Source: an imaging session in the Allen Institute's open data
# A motor cortex neuron that fired hardest when it could earn nothing

For 24 minutes, one neuron in a mouse's motor cortex controlled a water port. If the neuron fired during a trial, the port slid toward the mouth. It won water on about half the trials and never became more reliable. Yet it was far from idle: nine of its ten largest bursts began between trials, when the port could not move.

The cells recorded with it followed the task more faithfully than it did. Eleven were active while the mouse waited, fell silent when the port arrived and, as a group, took about ten seconds to recover. One answered all 49 rewards with nearly the same response. Another switched on after drinking had ended, while the port still stood in front of the face. The session shows a patch of cortex that tracked the consequences of success closely, while the one cell that produced success stayed poorly timed.

## The circuit and the experiment

Layer 2/3 of motor cortex combines sensory and other cortical input and sends a strong projection to layer 5, whose cells reach the brainstem and spinal cord. A brain-computer interface lets an experimenter make one of its neurons the cause of reward, and then watch how that neuron and its circuit respond.

Here, 27 hand-picked excitatory cells were imaged 125 µm deep in the primary motor cortex of an eight-month-old male mouse, head-fixed in a tube. The cells made GCaMP6s, a protein that brightens after spikes. Activity is given as the percentage rise above a cell's baseline brightness. A burst is an episode in which brightness at least doubled.

After nearly four minutes of rest came 102 trials. Each began with the port withdrawing and a tone. For up to 10 s, the port then stepped closer whenever the chosen cell, the conditioned neuron, exceeded a fixed threshold. After 6 mm of travel, a lick released water. The port stayed where it was until the next trial, which waited until the neuron was quiet. Imaging failed during parts of 11 trials, which are left out of success rates, and was also interrupted after 19 of the 49 rewards.

This session had one unusual feature. After every trial, or after the drink if there was one, the rig triggered a blue light, typically for 2.5 s. The mouse had earlier received two brain injections of unrecorded material, so the light may have been a deliberate manipulation of the circuit. The records do not say what it illuminated, or whether any cells carried a light-sensitive protein. All measurements below come from this one session in one mouse.

## The conditioned neuron spent most of its signal between trials

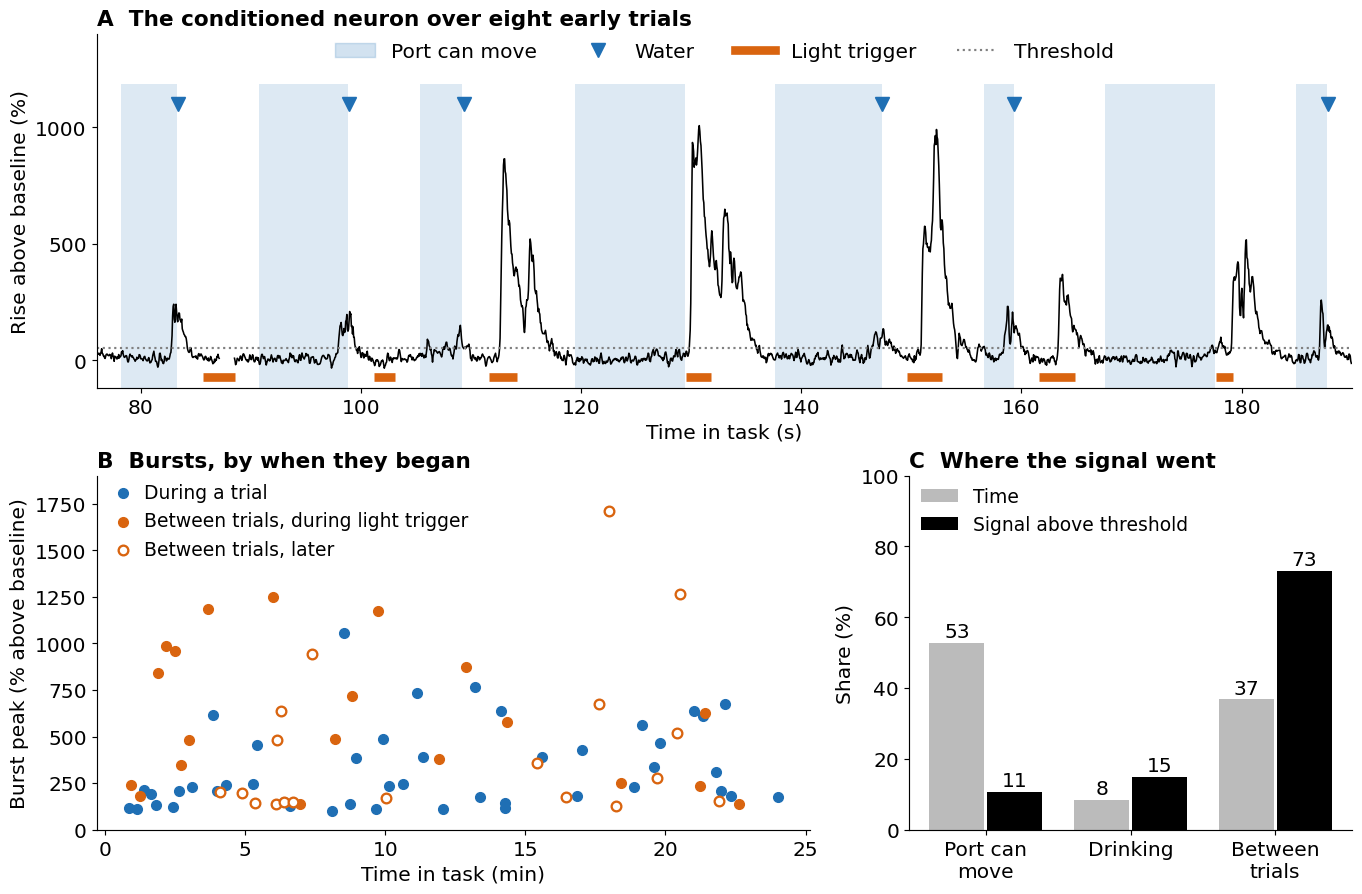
One burst was usually enough to win. Of 45 bursts that began during a trial, 43 were in rewarded trials, and water arrived a median of 0.9 s after the burst started. In a typical success, 80% of the port's steps came in the final second. In a typical failure the port took a single step.

The port was free to move for 53% of the time, but those periods held only 11% of the neuron's above-threshold signal. The intervals between trials took 37% of the time and held 73% of the signal. Bursts between trials were taller, with a median peak of 380% against 230%, and longer, at 2.9 s against 1.9 s.

The rules exaggerate this contrast, because a burst ends a trial but prolongs an interval. A fairer measure is how often a quiet neuron started a new burst. That rate was 4.1 per minute during trials and 6.8 between them. The excess came mainly after rewards, when the neuron paused for the drink and then rebounded at 9.4 bursts per minute (p = 0.003). After failures its rate was 4.9, much as in a trial.

The light's part in this is unclear. Brightness across the cells dipped by about 3% at the trigger, which suggests that something did switch on. The 20 bursts that began under the light had a median peak of 530%, against 200% for the 19 that began later in the interval. But several of the later ones were only the tails of earlier bursts, and without them the difference was unreliable. The two largest bursts of all began after the light had gone off.

Direct excitation by light fits poorly. Bursts started no more often under the light than after it, and at delays scattered from 0.3 to 2.1 s. After failed trials, where drinking could not confuse matters, none of the 27 cells responded consistently to the trigger. An indirect effect, such as a flash that sometimes made the mouse move, remains possible. No trial lacked the light, so its effect cannot be separated from that of a trial simply ending.

## The neuron became more active, but no better timed

In other work with this task, mice improved within minutes. Across 78 sessions in ten mice, success rose by about 23% by the fortieth trial and the conditioned neuron's response roughly doubled (Daie and colleagues, bioRxiv, 2026).

This neuron did not follow that course. It won 27 of 45 usable trials in the first half and 20 of 46 in the second, with no significant trend. It started 4.2, 4.8 and 3.3 bursts per minute of trial time in successive thirds of the session. Its baseline dimmed by 6% against the fixed threshold, too little to hide an improvement.

It was more active than at rest, where it made 1.6 bursts per minute against 3.8 over the whole task. Its resting activity would have won roughly 25 to 35% of trials, compared with the actual 52%. But ten-second windows placed at random in the task would have won about 45% if they began, like real trials, with the neuron quiet. The real trials gained no clear advantage from being announced by a tone (p = 0.2).

Two things did change modestly in the direction of learning. Bursts during trials grew, from a median peak of 210% in the first third to 335% in the last (p = 0.03). The neuron's average correlation with six main partners also rose, from zero at rest to 0.19 in the first half of the task and 0.31 in the second. The resting figure depends on only six bursts, and the rise between halves mostly on the largest signals, so both are uncertain.

Taller bursts bought little, since modest ones already brought the port home. What limited reward was whether a burst started at all. The simplest reading is that engagement in the task raised the neuron's activity generally, without linking it to the tone.

## Bursts came with a shift of the brain and faded as the port arrived

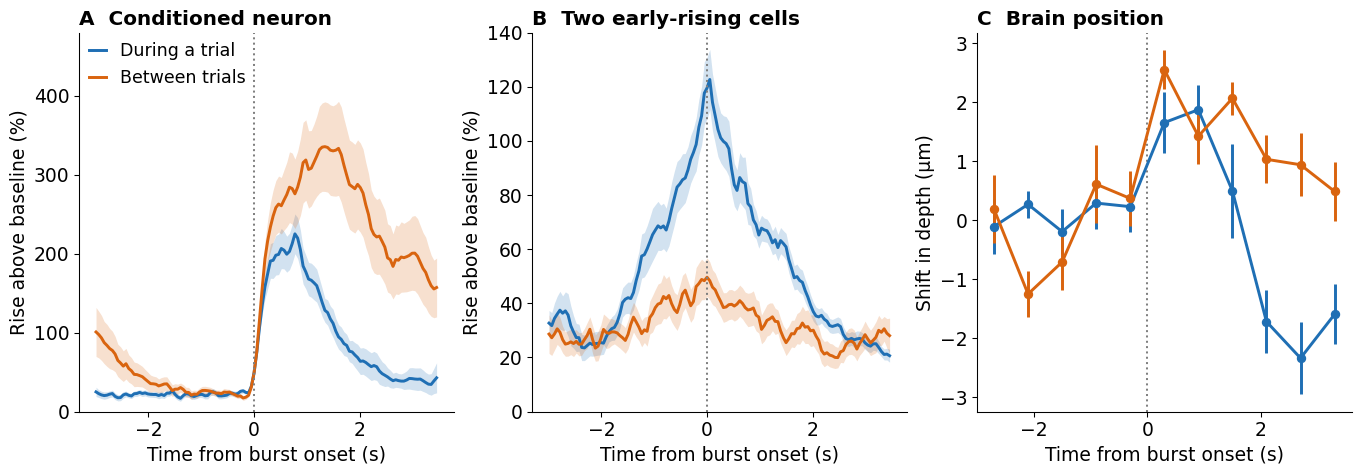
Bursts inside and outside trials began alike, and their sizes did not differ reliably during the first second. Between 1.5 and 2.5 s after onset, however, bursts within trials had fallen to a median of 43%, while those between trials remained at 128%. The neuron began no new burst during the drinking period of any trial. Some of the size difference may therefore arise because success interrupts whatever drives the cell. Water itself came too late to start the decline, since the signal peaked before it on 40 of 49 rewards. The approaching port, or the mouse getting ready to lick, is a better candidate.

The neuron's drive probably involves a movement, although the body was not tracked here. With both kinds of burst, the brain shifted about 2.4 µm in depth, and during drinking it shifted about 3 µm the other way. The shift is unlikely to have created the bursts. It was unrelated to their size, which varied more than tenfold, and half of all comparable shifts occurred with the neuron quiet. A reasonable guess is that the neuron fires during a particular action or posture, which the mouse abandons in order to drink.

Two cells rose about 0.6 s ahead of the conditioned neuron during trials, but much less between trials. The stronger of them averaged 120% in the second before a burst within a trial, and 59% before a burst between trials.

Much of that difference may come from the trial's own events. Nine in ten bursts within trials closely followed the trial's opening or small early steps of the port, and both cells responded to each of these. A lone step with no burst took the stronger cell from about 40% to 80%. Before the few bursts that followed neither event, it was no more active than before bursts between trials. Only about one in five of its activations during trials was followed by a burst within two seconds, so it was not a dependable trigger.

## The task divided the cells into two opposed groups

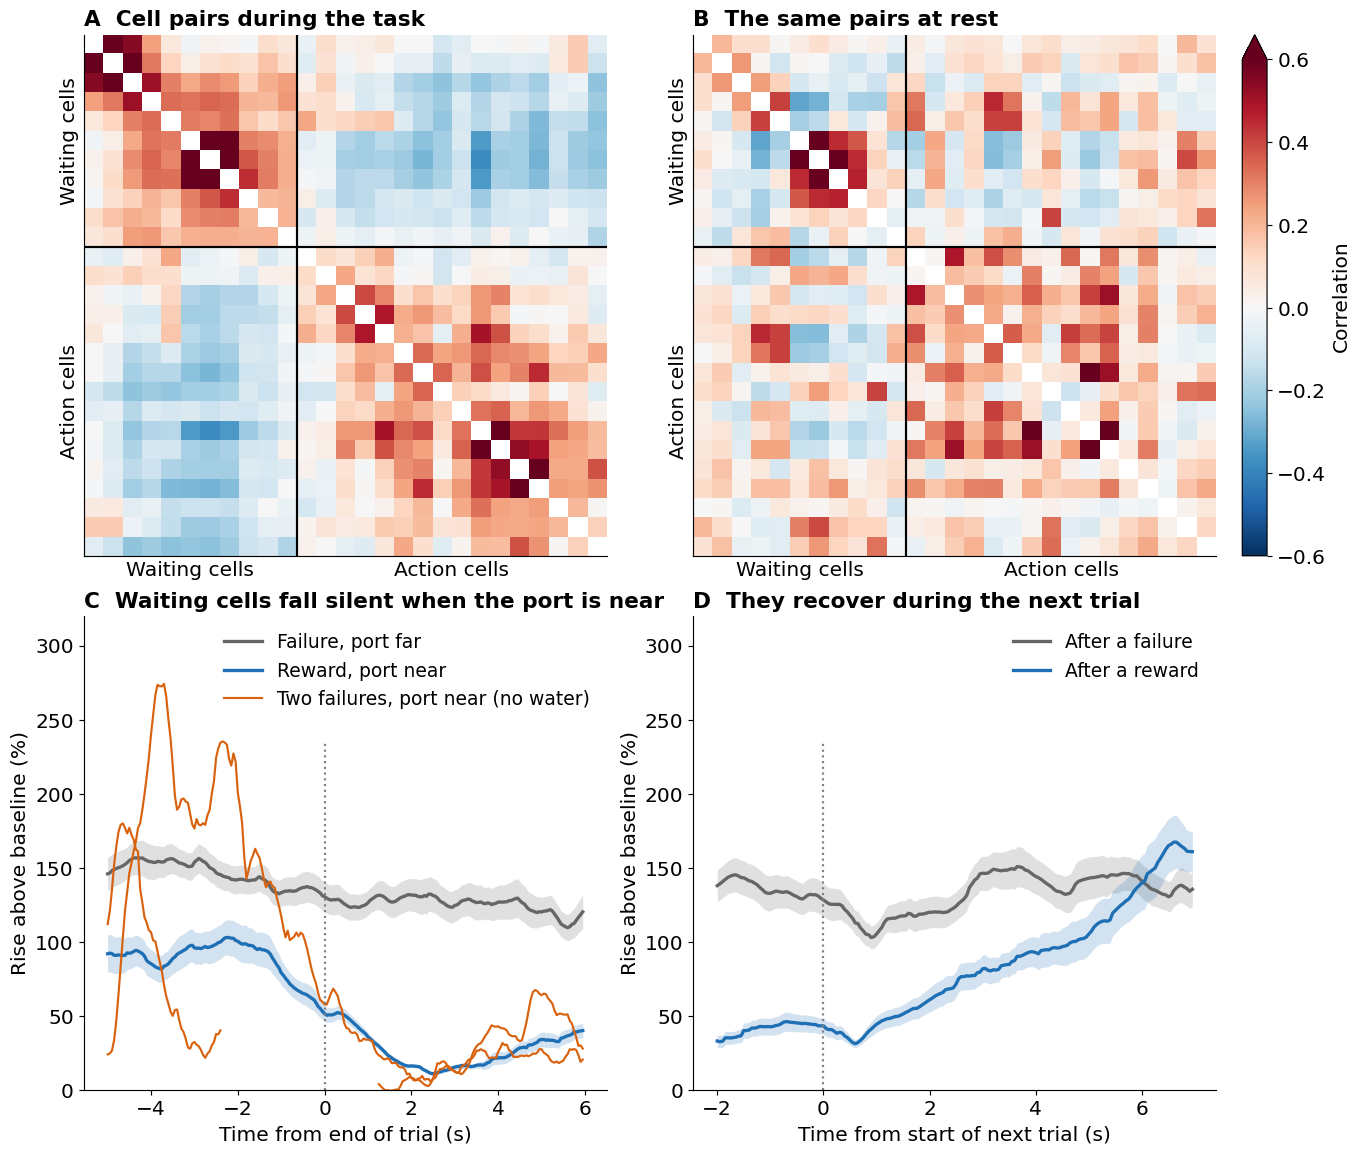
During the task, the cells fell into two groups. Eleven, here called waiting cells, were most active in the long stretches when the port stayed away. The other 16, called action cells, included the conditioned neuron and were mostly active around trial starts, bursts or rewards. The names describe timing and are not known cell types. The same eleven cells grouped together when each half of the session was considered alone.

The groups tended to alternate. Leaving out the conditioned neuron, their average activities had a correlation of −0.39, where chance gave values within about 0.1 of zero. Accounting for brain motion weakened this only slightly, to about −0.32. The opposition was also present, at −0.26, in runs of failed trials without water. Background glow shared among the cells would tend to make them rise together, so it is a poor explanation.

Minutes earlier, at rest, this division was absent. The two groups were then slightly positively correlated, at 0.17. Pairs of waiting cells averaged a correlation of only 0.06, against 0.26 in the task. The overall pattern of pairwise correlations at rest matched the task pattern at just 0.34, whereas equally short stretches of the task matched the remainder at 0.85 to 0.91.

Some small clusters survived the change, including three waiting cells that were tightly coupled in both conditions. Such clusters may reflect lasting connections or shared inputs, although the closest pair could be two parts of one neuron. The larger division was already present in the first minutes of the task. It probably arose because the task pushed the animal between two behavioural states, and it need not imply any rewiring.

## Each success silenced the waiting cells into the next trial

The waiting cells averaged 92% a few seconds before a reward and 13% about two seconds after it, which is close to their noise floor. All eleven declined, and the group declined on all 42 rewards with clean imaging throughout. During failed trials they averaged 131%, well above their resting level of 76%.

Their decline began slightly before the winning burst, so water did not start it. Nor was the conditioned neuron's firing enough to sustain it. After 15 unrewarded bursts that followed failed trials, the waiting cells on average dipped briefly and were back at 140% within about three seconds. After rewarded bursts that began from a similarly high level, they were at 16%.

Water may not have been needed at all. On two failures the port stopped about one step short of its goal, and over the next few seconds the waiting cells averaged 19% and 24%. These were the lowest values of 50 failures, against a typical 116%, and close to the level after a reward. Two trials are thin evidence, but they point to the nearby port, or what the mouse does about it.

After a reward, the silence long outlasted licking, which ended after about two seconds. The next trial began a median of 7.6 s after the water. Just before it, with the port still near, the waiting cells stood at 43%, compared with 133% after a failure. Two to four seconds into that trial they were still at 82% against 139% (p = 0.001), and the gap closed over the next few seconds.

This trace of the last trial had no clear effect on success. The mouse won 56% of trials after a reward and 49% after a failure (p = 0.53), and the waiting cells' activity before a trial did not predict its outcome. The conditioned neuron did tend to fire sooner after a reward. In a trial's first three seconds it started 7.5 bursts per minute, against 2.2 after a failure, though these rates rest on only 18 bursts.

Other work has found that mouse motor cortex carries the outcome of one trial into the next (Levy and colleagues, Neuron, 2020). The silence here resembles such a memory but need not be one, because every reward also left the port at the mouth. A plausible guess is that the nearby port holds the mouse in a posture or state of arousal that removes these cells' usual input, and that this state takes a few seconds to fade.

## One cell gave nearly the same response to every drink

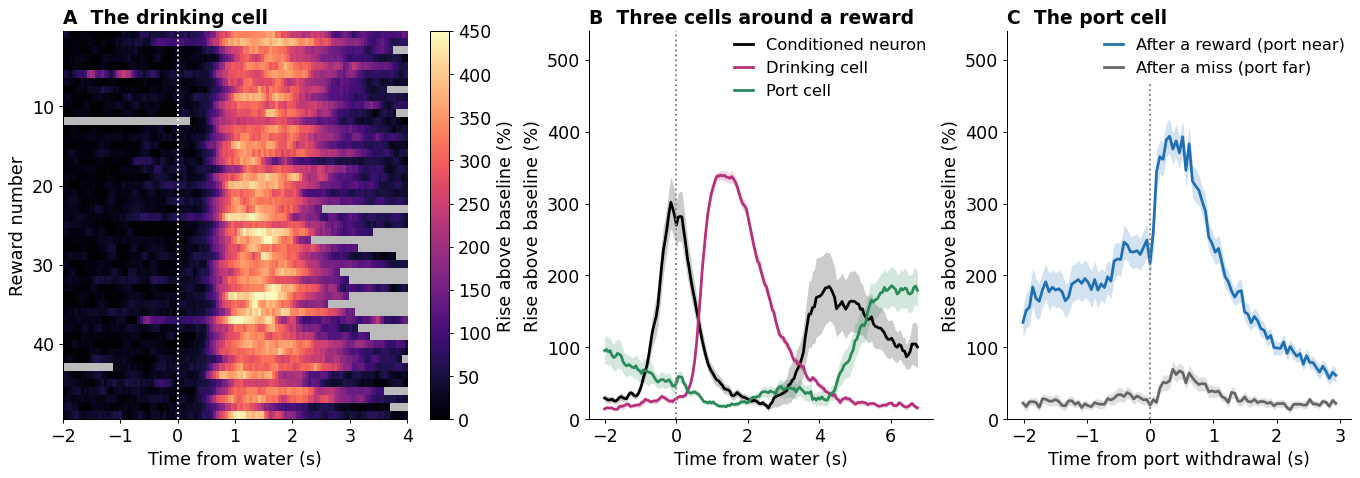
The most reliable cell was almost silent at rest. It responded to all 49 rewards, with rises between 230 and 410%. Its response varied from trial to trial by only 13% of its mean, compared with 84% for the conditioned neuron at reward. Grey patches in the figure mark lost imaging.

This drinking cell was late as well as precise. It reached half its peak 0.72 s after the water valve opened, and the middle half of trials fell between 0.67 and 0.77 s. By then the mouse, licking about seven times a second, was several licks into the drink.

The response did not fade over the session, and it was unrelated to how long the mouse had waited or how large the winning burst had been. Nor did it count licks, since bouts with more licks gave slightly smaller responses. Four short bouts without water left it at 20 to 80%, and similar brain displacements outside drinking left it at baseline.

The cell probably follows a stereotyped part of consumption, such as fluid in the mouth or the jaw and tongue movements that handle it. The dry bouts were too few and too brief to separate water from sustained licking.

## Another cell marked the port left near the face

A second specialist, the port cell, stayed mostly quiet during drinking and switched on a median of 5.3 s after the water, at a time unrelated to the light going off. In the last second before the next trial, it exceeded 100% after 33 of 40 rewards but after only 6 of 50 failures. When the port withdrew after a reward, the cell jumped by a further 127 percentage points. Most of that jump took about a tenth of a second and came before the tone.

Activity that builds before a trial can look like preparation, and the study by Daie and colleagues gives preparatory cells a central role in learning this task. This cell may have a plainer explanation. Its level did not predict how quickly the next trial was won. On both failures that left the port one step short, it reached 120 to 130% without any water, whereas it passed 100% after only 4 of the other 48. This favours touch or exploration of the nearby port over a memory of reward.

The port's retreat also seemed to matter to the stronger early-rising cell. After failures, when the port had little distance to withdraw, its response at trial start fell from 81% to 15% between the first and last thirds of the session. After rewards, when the port made its full retreat, the response changed little, from 125% to 114%. The cell may have habituated to the tone while still answering the port.

## What the session suggests

Drinking and the arrival and departure of the port each left a large, repeatable mark on this small sample of layer 2/3. Those marks alone did not bring better control. The conditioned neuron could produce far more activity than the task required, but it started bursts no more often during trials than outside them, and most readily just after a drink.

One guess is that the circuit never received a clear lesson about timing. Many of the neuron's biggest bursts went unrewarded, while four that began just before a trial spilled into it and won water in under a second. Another is that the blue light interfered with learning, which would take sessions without it to decide.

